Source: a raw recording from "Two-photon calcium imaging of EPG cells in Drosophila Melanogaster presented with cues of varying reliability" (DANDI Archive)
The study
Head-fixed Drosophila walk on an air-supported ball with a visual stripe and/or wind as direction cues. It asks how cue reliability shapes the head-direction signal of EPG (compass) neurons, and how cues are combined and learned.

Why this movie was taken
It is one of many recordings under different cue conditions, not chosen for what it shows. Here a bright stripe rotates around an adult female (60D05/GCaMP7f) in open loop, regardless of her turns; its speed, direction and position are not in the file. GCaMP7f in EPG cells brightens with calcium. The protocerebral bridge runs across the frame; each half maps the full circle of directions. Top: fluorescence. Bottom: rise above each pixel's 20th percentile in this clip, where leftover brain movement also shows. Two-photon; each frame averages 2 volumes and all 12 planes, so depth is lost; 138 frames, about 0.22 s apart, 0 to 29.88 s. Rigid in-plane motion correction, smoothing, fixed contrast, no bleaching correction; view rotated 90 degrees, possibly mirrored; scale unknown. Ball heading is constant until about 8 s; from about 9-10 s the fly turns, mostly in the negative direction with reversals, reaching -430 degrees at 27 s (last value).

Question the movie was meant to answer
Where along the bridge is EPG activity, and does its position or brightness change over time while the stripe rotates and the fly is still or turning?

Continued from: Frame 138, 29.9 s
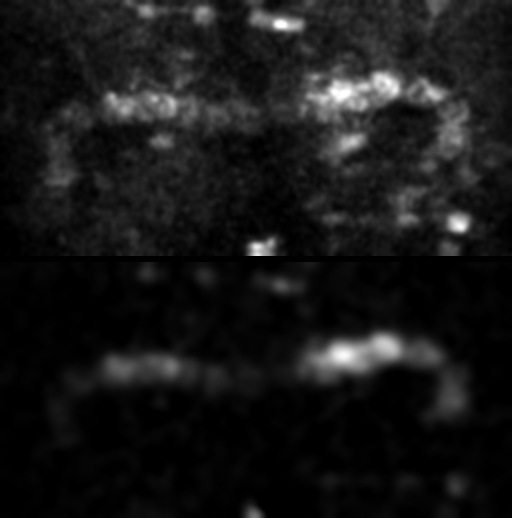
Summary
EPG neurons hold head direction as a bump of activity, which probably persists through local excitation and broad inhibition and is copied into both halves of the protocerebral bridge. While the fly was still, the bump was weak: it faded by 1.3 s, re-formed at a second position by 2.0-2.6 s, glided from there, reached near its first position by 4.1-4.6 s, faded by 7.0 s and re-formed at the second by 7.9 s. Around turn onset, at 9.6-9.8 s, it became much stronger and kept the same rhythm. It stepped outward in the second half and toward the midline in the first near 9.7, 15.3, 21.0 and 26.7 s, and began to slide back near 12, 17.6, 23.3 and 29.2 s. Activity spread around the ring near 18.3, 24.2 and 29.9 s, and sharpened within about 0.7 s after the first two. Stripe input through ring neurons is the likeliest pacemaker, with self-motion probably adding strength.

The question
Partly answered. EPG activity occupies one stretch of each bridge half, offset as two copies of one heading should be, and both its position and brightness change. The pattern repeats about every 5.5 s during stillness and 5.7 s during turning, in phase, so turning is not required for the cycle. After about 9 s the bump is much stronger (compare 4.6 and 10.3 s), as expected if turning raises bump amplitude (PMC9729112). Two other open-loop recordings, one of this fly and one of another that turned differently, share a cycle of about 2.0 s, as a common stimulus would impose. Two further open-loop recordings showed no clear regular cycle, and neither did a closed-loop one. Her turning matches the outward excursions roughly, but the later slides back begin before she turns back and are much larger than those turns, so self-motion alone is unlikely. Without stripe position, and with ball samples only every second and ending at 27 s, the movie cannot show the offset between stripe and bump or how each input is weighted.

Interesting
1. The bump flattens at each of the last three returns, and only weakly at the first, near 12.8 s. Most activity slides back while a weaker branch carries on around the ring, and the two then merge. Stripe and self-motion inputs may conflict, or the stripe may cross a region behind her that she sees poorly. The recurrence is clear; the cause is uncertain. Align bump width to stripe azimuth and turning speed, and repeat in darkness.

2. When she turns, the strong bump mostly retraces its path, creeping then jumping, while the weak bump during stillness only visibly moves one way. The second half's outer tip stays weak here but became clearly brighter in the other recording of this fly, so poor labelling alone does not explain its weakness. Self-sustaining activity may resist visual drive there. I am fairly sure of the pattern, less sure of the cause. Image the ellipsoid body, where a full circle would be unmistakable, at several stripe speeds.

3. The first half dims relative to the second when the bump passes its outer-middle glomeruli. These were also weak in the other recording of this fly, which favours labelling or response differences over unequal left-right drive during turns, with moderate confidence. Compare left and right turns at matched bump positions, normalizing to a calcium-insensitive marker.

